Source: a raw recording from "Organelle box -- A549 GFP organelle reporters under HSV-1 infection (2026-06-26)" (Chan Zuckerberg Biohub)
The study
Live A549 human lung adenocarcinoma cells, each well carrying one GFP-tagged organelle marker (NPM1, H2BC21, SLC3A2, ACTB, G3BP1 or CLTA), are left uninfected or given mCherry-tagged herpes simplex virus 1 (HSV-1) at MOI 3. They are filmed on a spinning-disk confocal.

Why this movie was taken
It is one of 32 infected fields with the CLTA marker (wells B6, C6); 9 uninfected fields (well A6) are the control. Nobody chose it for what it shows, so it may be uneventful. Top left: GFP-CLTA, marking clathrin-coated vesicles, as a maximum projection that may not span the cells' whole depth. Top right: label-free phase, one plane. Bottom left: viral mCherry, a reporter that fills infected cells, one plane. Bottom right: Hoechst (DNA), one plane. Seven frames, at 0, 3, 6, 9, 12, 15 and 18 h after virus was added; 0.352 µm per pixel. Cells can move, divide or detach unseen between frames. Fluorescence is reduced in size and shown with gamma 0.7 and fixed contrast; the brightest parts can saturate. Bleaching, drift and focus are uncorrected. Fields of one well may overlap and are not independent replicates.

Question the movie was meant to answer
Over 18 h after HSV-1 is added, do the clathrin marker, cell shape, nuclear DNA stain and viral reporter change, and if so when and in which cells?

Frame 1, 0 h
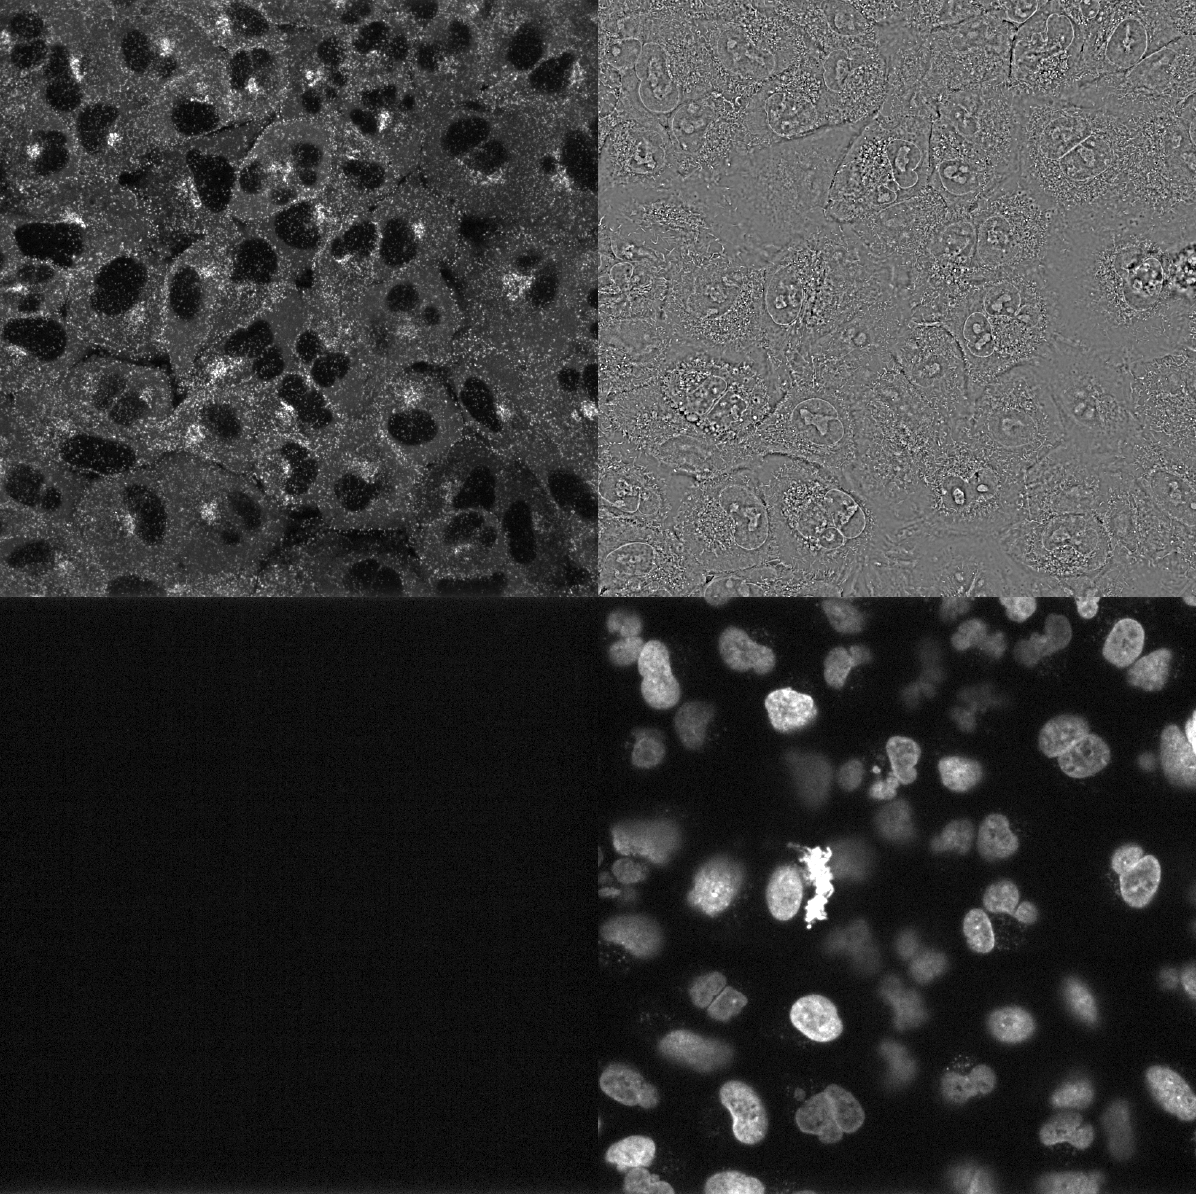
These A549 lung epithelial cells are spread and adherent and show no sign yet of viral gene expression. They form a nearly confluent sheet, with nucleoli and granular cytoplasm clear in phase. Clathrin light chain A is part of the coat that buds vesicles from the plasma membrane during endocytosis and from the trans-Golgi network and endosomes. GFP-CLTA fits this: fine puncta are scattered through each cell, a brighter cluster sits beside many nuclei, probably Golgi and endosomal coats, and a diffuse cytosolic pool surrounds dark nuclei.

Many cells have lobed, paired or multiple nuclei, so this abnormality precedes any effect of infection. Hoechst brightness varies with DNA content, chromatin compaction and whether a nucleus lies in the focal plane. One intensely stained, ragged bar is unlikely to be a mitotic plate: at about 29 µm it is more than twice as long as the mitotic plates in uninfected fields, and it lies between two intact nuclei in spread cells. It is probably DNA shed from a dead cell.

HSV-1 must enter, deliver its genome to the nucleus and begin expression before mCherry accumulates, so the blank reporter does not exclude bound or entering virus. At MOI 3, about 95% of cells should receive an infectious particle if delivery is random. The experiment asks whether replication then alters clathrin traffic, adhesion and chromatin.

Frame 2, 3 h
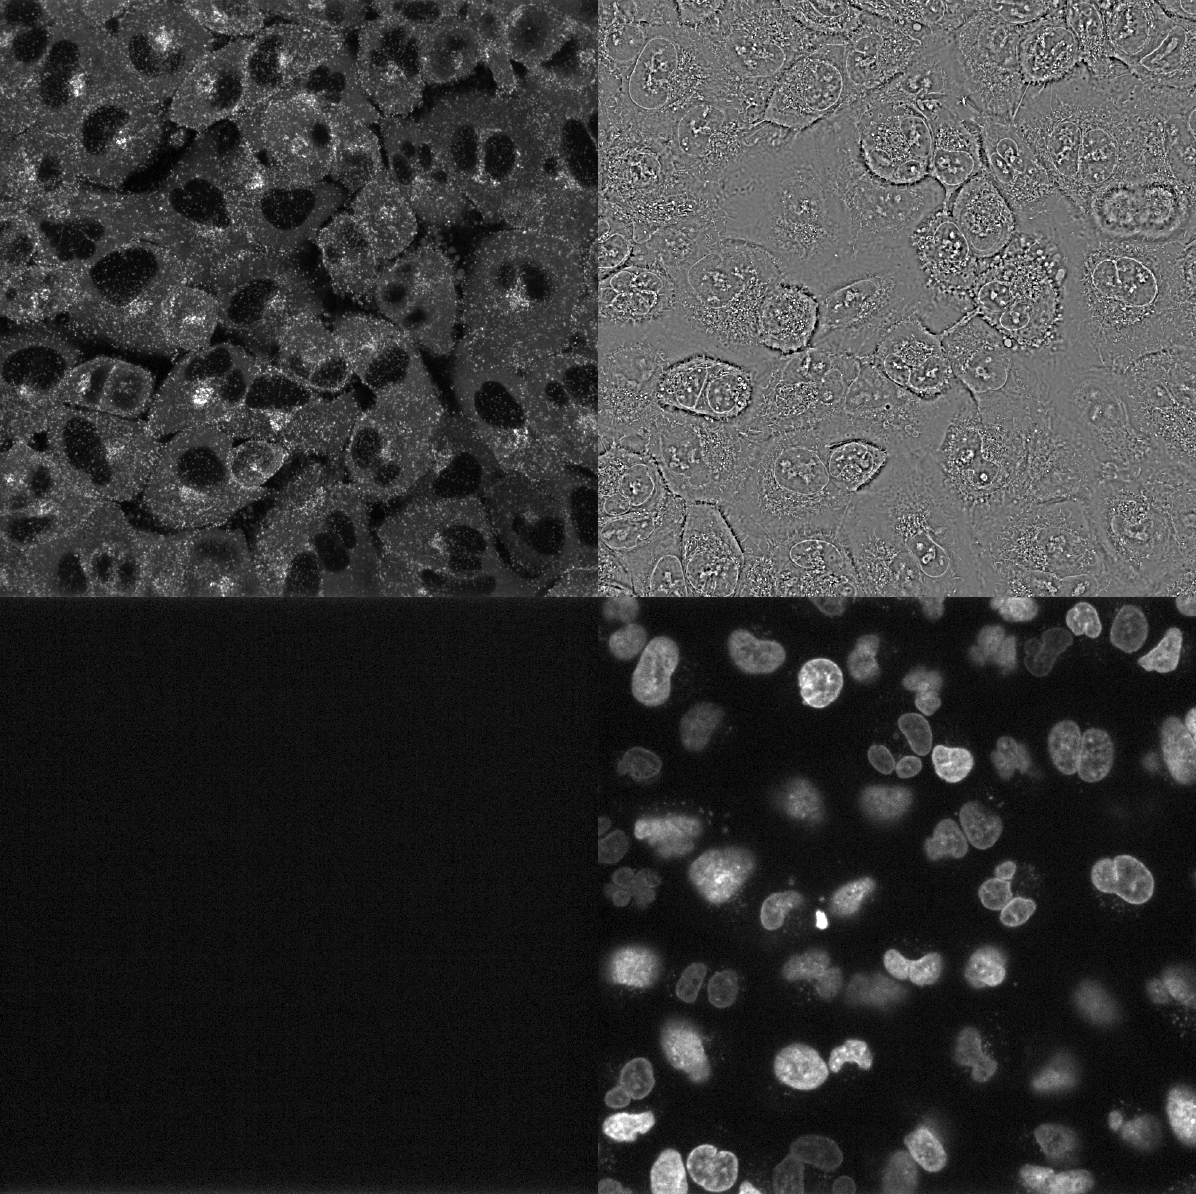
The epithelial sheet is loosening before any viral reporter appears. Cells have drawn in their margins, so dark gaps now separate GFP-CLTA-filled neighbours, and several have become compact with scalloped borders, joined by thin tethers that are probably retraction fibres. Actomyosin contraction and weakening adhesion would produce this shape. The loss is small so far, with cell cover falling from about 97% to 95%, but uninfected fields, which start sparser, gain cover over the same 3 h. That argues against general imaging stress and favours the virus inoculum or early HSV-1 gene products acting before mCherry accumulates.

Clathrin organisation largely persists: puncta and juxtanuclear clusters remain, and the stronger signal in compact cells may simply reflect their greater thickness. Many nuclei now show crisper rims and internal texture, a shift not matched in uninfected fields. Thickening cells may have lifted their nuclei into the focal plane, although early chromatin change is possible.

The ragged DNA bar has gone, leaving a small compact body between two nuclei. These match the two nuclei that flanked the bar, so nothing here shows a division; loose DNA that was displaced or broken up fits better.

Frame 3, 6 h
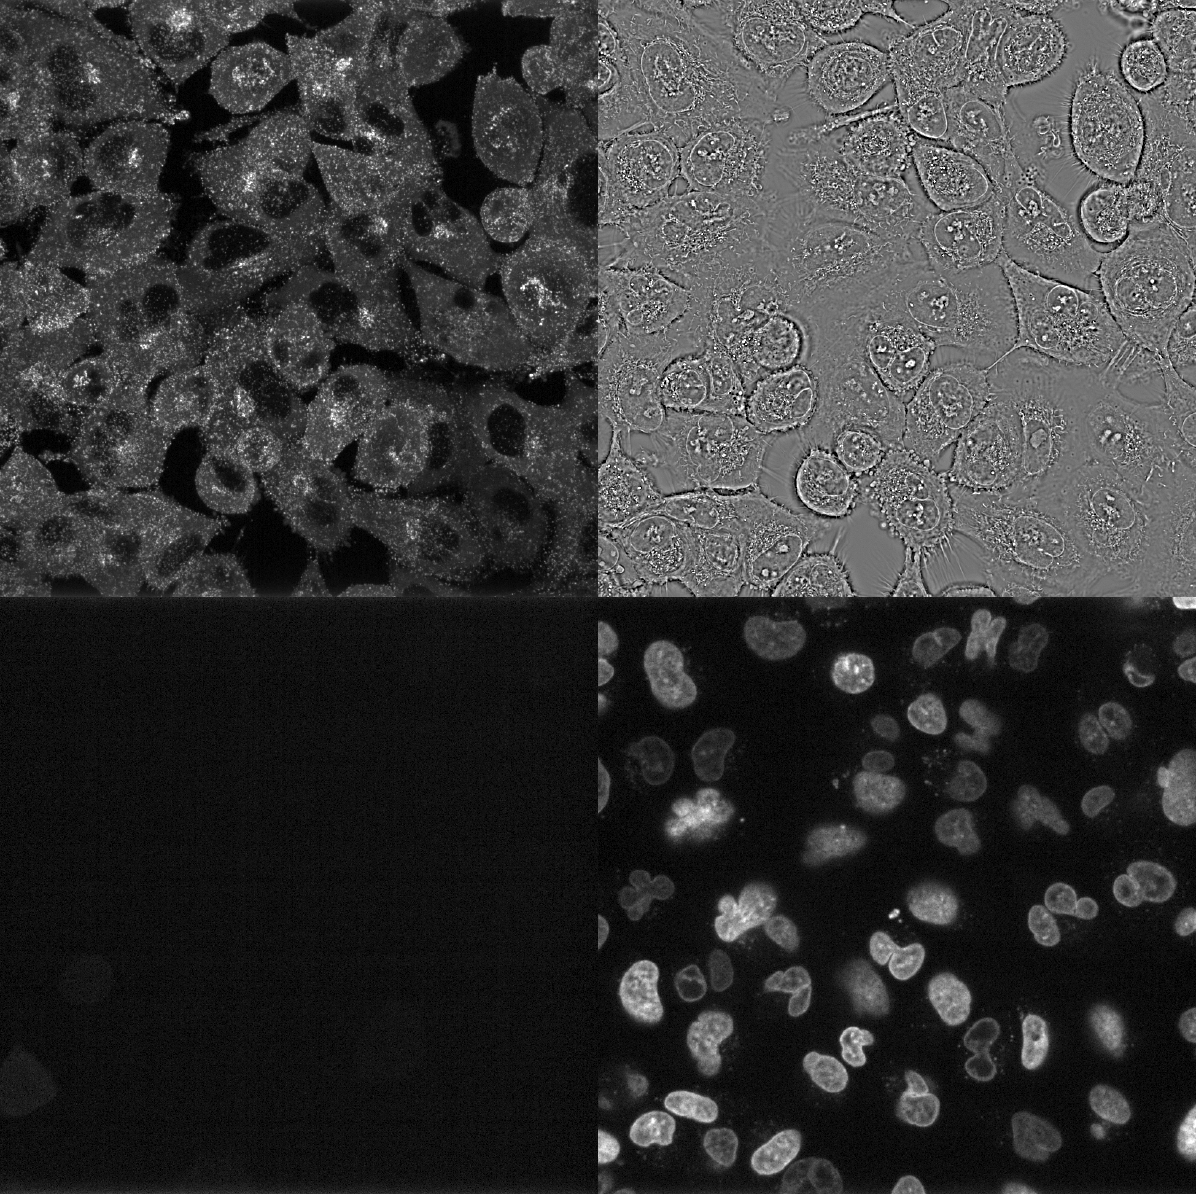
Viral gene expression has become detectable: faint mCherry now fills a few cells, clearest in a wedge-shaped cell and a compact neighbour near one side of the field. Most cells remain blank although MOI 3 should reach nearly all of them, so entry, early expression or reporter maturation probably varies between cells. With another mCherry HSV-1 at MOI 5, onset differed between cells by more than 3 h (PMC5671993).

The compact reporter-positive cell has a nucleus with Hoechst concentrated at its rim and in a band across a dark interior. A two-lobed, rim-stained nucleus lies within another very faint mCherry patch. In other HSV-1 work, growing viral replication compartments push host chromatin outward (PMC6832731), which would fit, but one focal plane leaves this tentative. A crescent-shaped nucleus in a rounded cell with at most a trace of mCherry could be early infection or apoptosis.

The sheet keeps loosening: cover falls to about 88%, more cells round up and retraction fibres persist, mostly in cells without detectable reporter. Uninfected fields keep filling in over the same hours, so the retraction goes with virus exposure even though it runs ahead of mCherry. GFP-CLTA puncta and juxtanuclear clusters persist, including in the compact positive cell, so clathrin coats have not collapsed.

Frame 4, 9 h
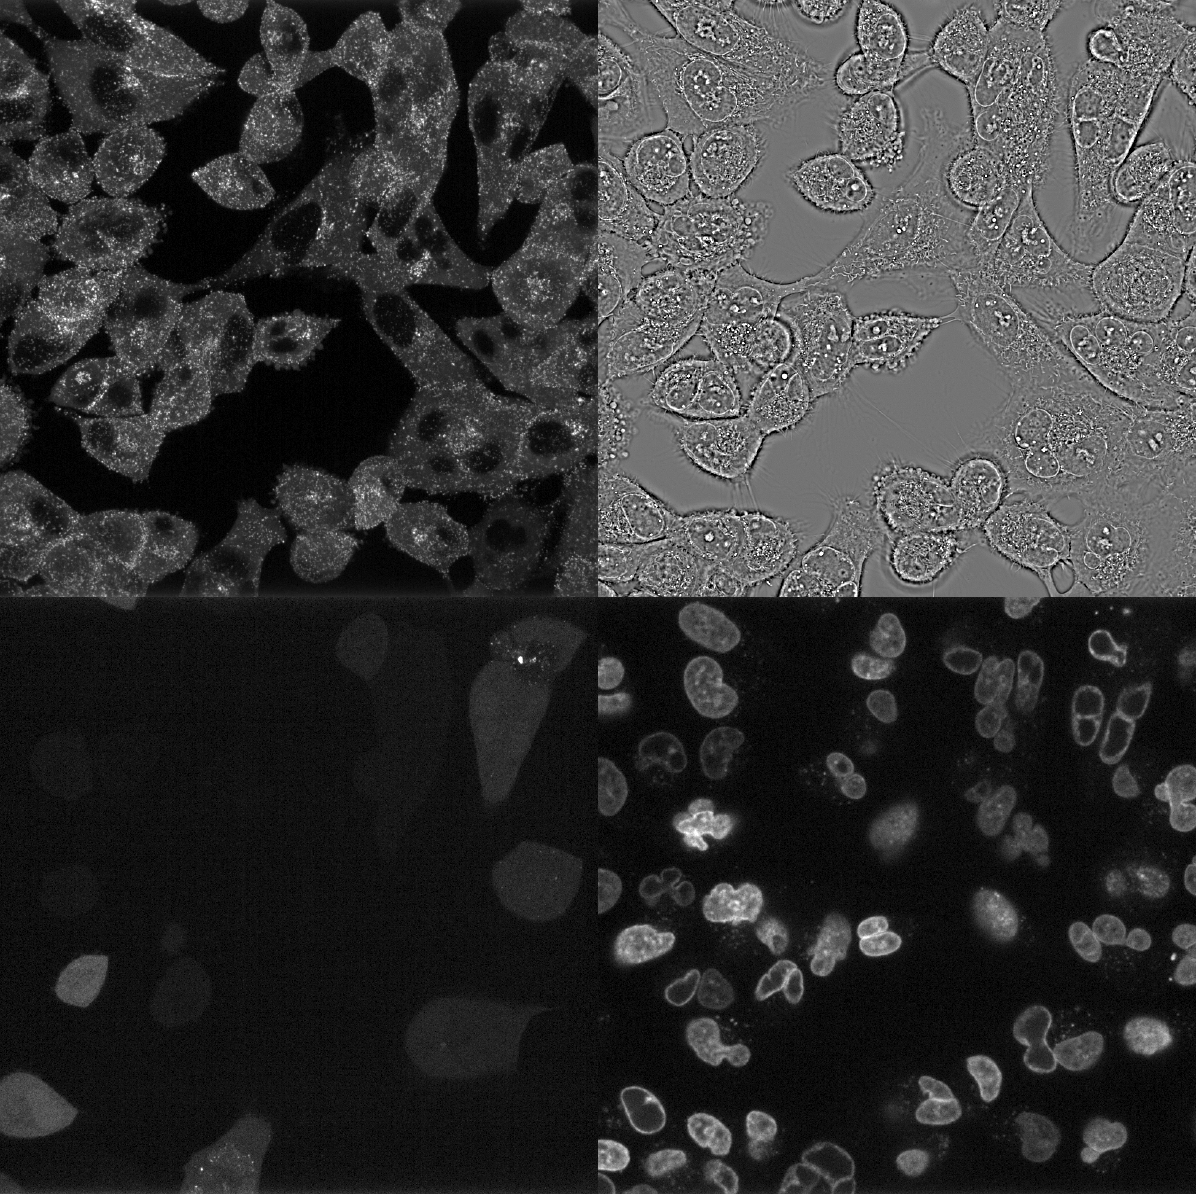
Viral gene expression has spread and strengthened: mCherry now fills roughly a dozen cells, and the wedge-shaped and compact cells positive at 6 h are much brighter. Intensities still differ widely, so infection is advancing asynchronously. Bright mCherry puncta have also appeared in a few positive cells.

Nuclear remodelling now tracks the reporter between cells. Brighter positive cells mostly have a thin Hoechst rim around a dark interior, while most negative neighbours keep textured, filled nuclei. The compact cell has lost its central DNA band. The two-lobed nucleus stays hollow and now clearly lies in a broad positive cell, beside a filled nucleus that seems to share its cytoplasm. This strengthens the case for viral replication compartments displacing host chromatin to the nuclear edge, perhaps at different times in nuclei of one cell. The earlier crescent nucleus probably belonged to a cell that is now mCherry-positive, favouring infection over apoptosis.

Wide bare areas have opened as cells contract into clusters, leaving about 70% cover; some may have detached unseen. Uninfected sheets are nearly closed by now, so this is not normal behaviour, and the negative cells that retract may be infected ones whose reporter is late. GFP-CLTA puncta persist, but juxtanuclear clusters look weaker in several cells, including a large positive one. Golgi–endosomal dispersal is possible, since HSV-1 fragments the Golgi in Vero and HEp-2 cells (cited in PMC5572415), but shape and focus changes could contribute.

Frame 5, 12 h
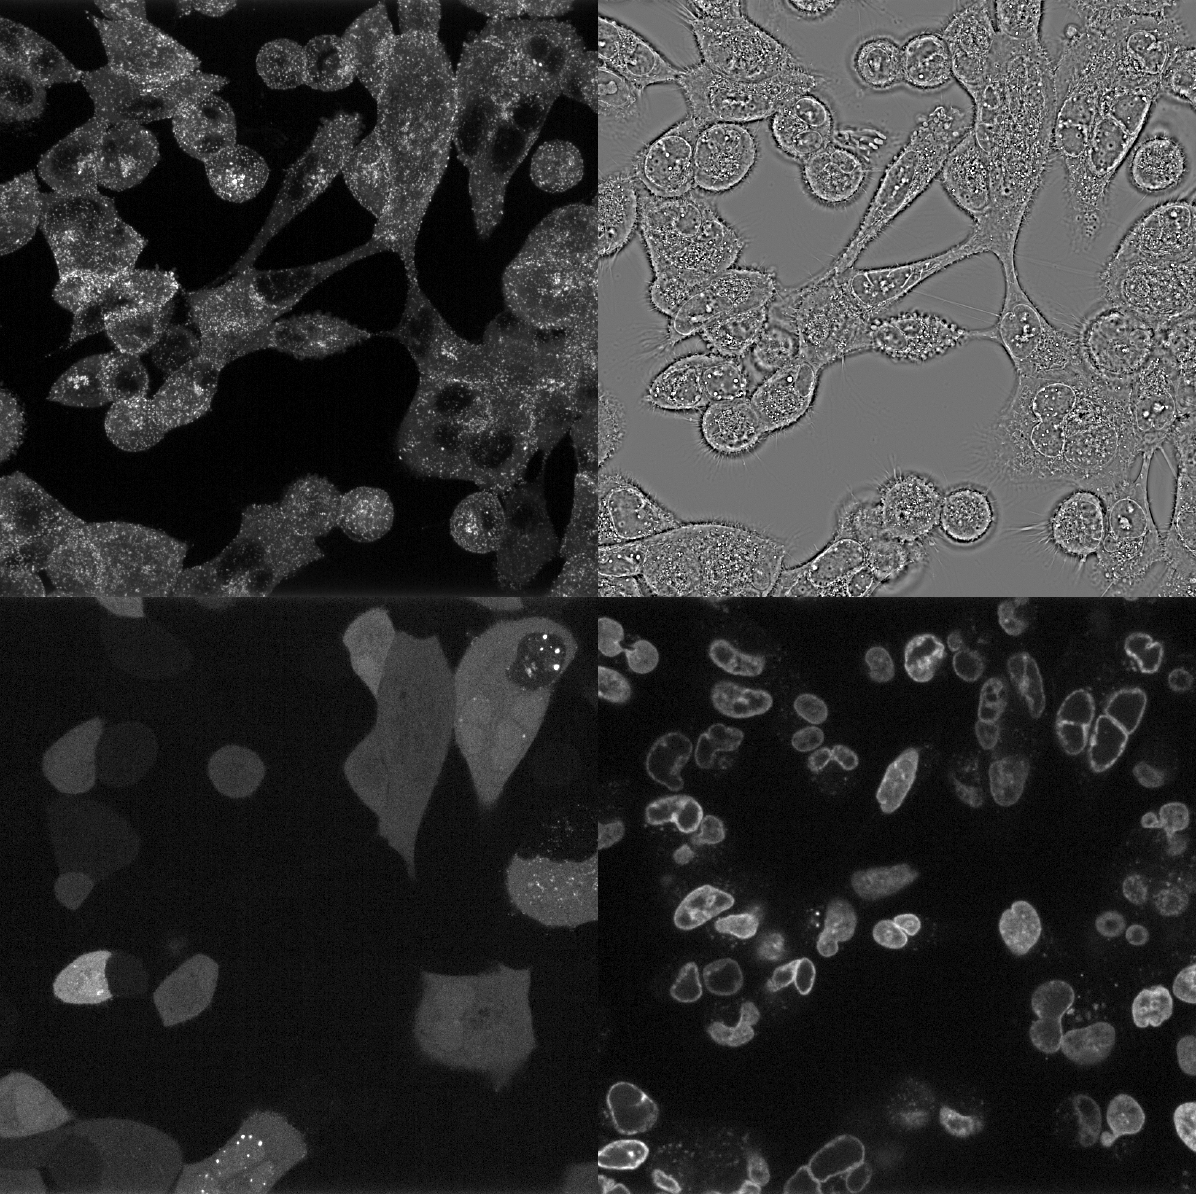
Viral gene expression is rising and recruiting more cells, with mCherry brighter in nearly all positive cells and newly obvious in others; it now fills about half of the cell-covered area, against a fifth at 9 h. The brightest is the compact cell that was already positive at 6 h, and it abuts a much dimmer neighbour at a sharp border, so these two have not freely mixed cytoplasm.

Nuclear remodelling has advanced: paired nuclei in a tapering positive cell are larger and hollower, as expanding replication compartments would produce. Yet the broad positive cell still holds a filled nucleus beside its smooth, rim-stained two-lobed one, while a nucleus with new dark patches lies where reporter is barely detectable. Reporter level therefore does not set chromatin stage.

Bright mCherry puncta now mark more cells than at 9 h, and some lie within a round area, poorer in diffuse reporter, around a rim-stained nucleus in the tapering cell's broad end. This could be a second cell overlapped or engulfed by the first; lysosomal accumulation or engulfed debris could explain the puncta.

Contraction continues, with cover falling to about 59% and leaving tapered cells, thin tethers and more rounded cells, many still reporter-negative. GFP-CLTA puncta persist, and the brightest mCherry cell retains its juxtanuclear cluster, arguing against general Golgi–endosomal dispersal.

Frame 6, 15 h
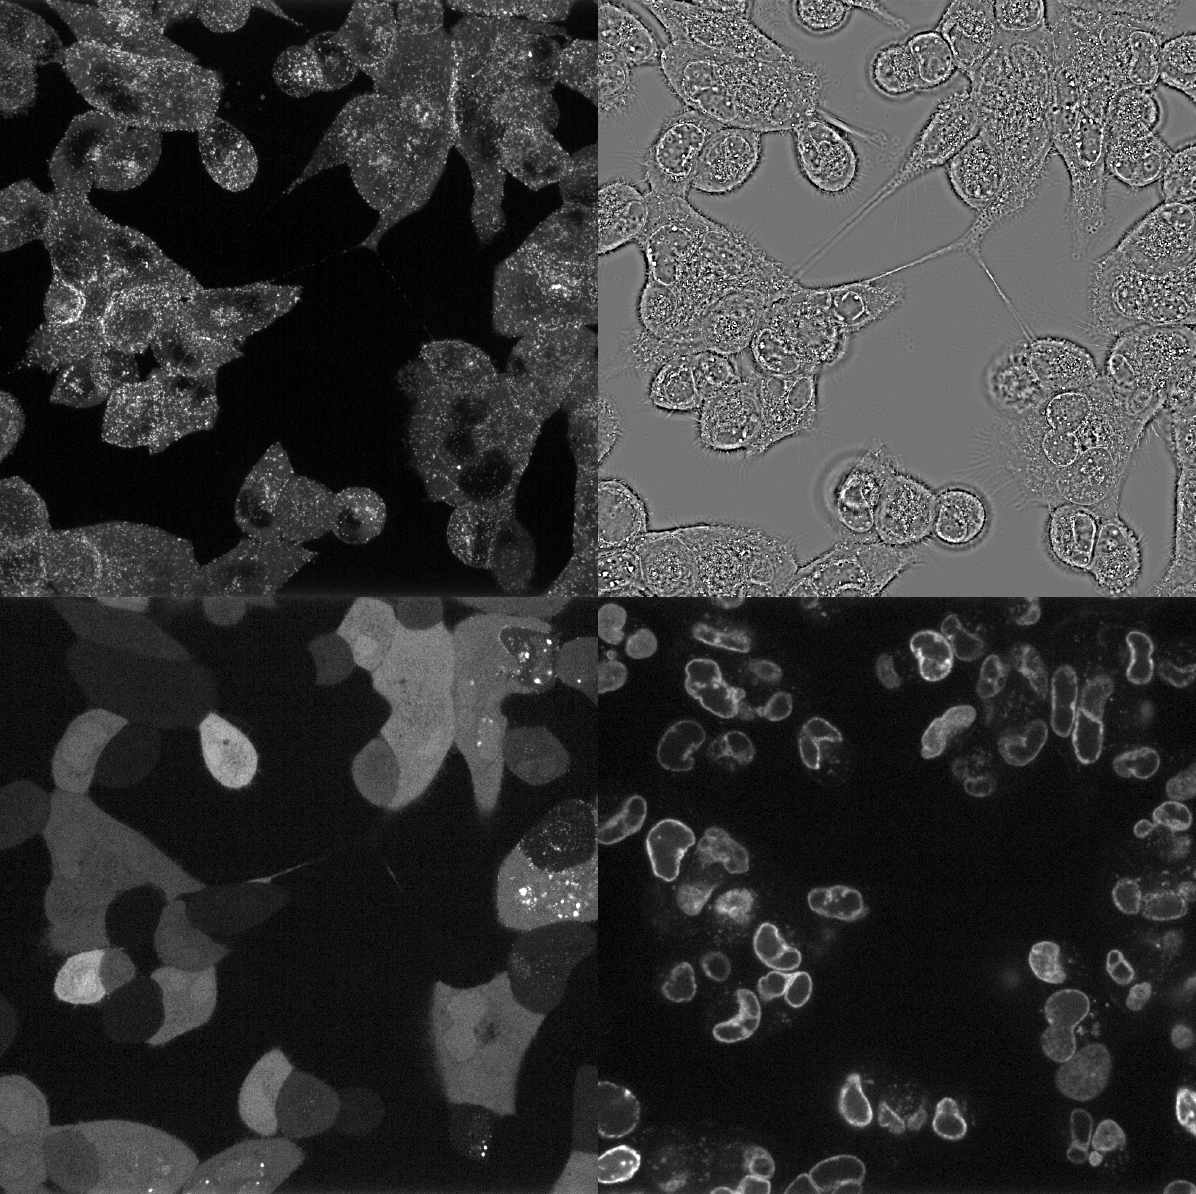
Viral gene expression is now nearly field-wide: mCherry has strengthened in most positive cells and appears in many that were blank, filling about 80% of the cell-covered area. A rounded cell that was dim at 12 h has become one of the brightest, its reporter rising more than fourfold. Its paired nuclei were already partly rim-stained at 12 h and are now cleaner, partitioned hollow profiles, so here chromatin displacement was under way before the steepest rise in reporter. Hollow nuclei are also more common in the left-hand cluster, as spreading replication compartments would produce. Yet the broad positive cell brightens while keeping one hollow and one filled nucleus, so the link remains loose.

Tapered cells bridging the central gap have pulled into clusters, leaving long tethers, some containing mCherry and therefore cytoplasm from infected cells.

Coarser mCherry puncta fill one bright cell, but others lie in cells with little diffuse reporter. That favours uptake of neighbour material or lysosomal accumulation, though neither is shown.

GFP-CLTA puncta and some juxtanuclear clusters persist. A bright line where two positive cells meet may be overlapping membrane or local coat enrichment.

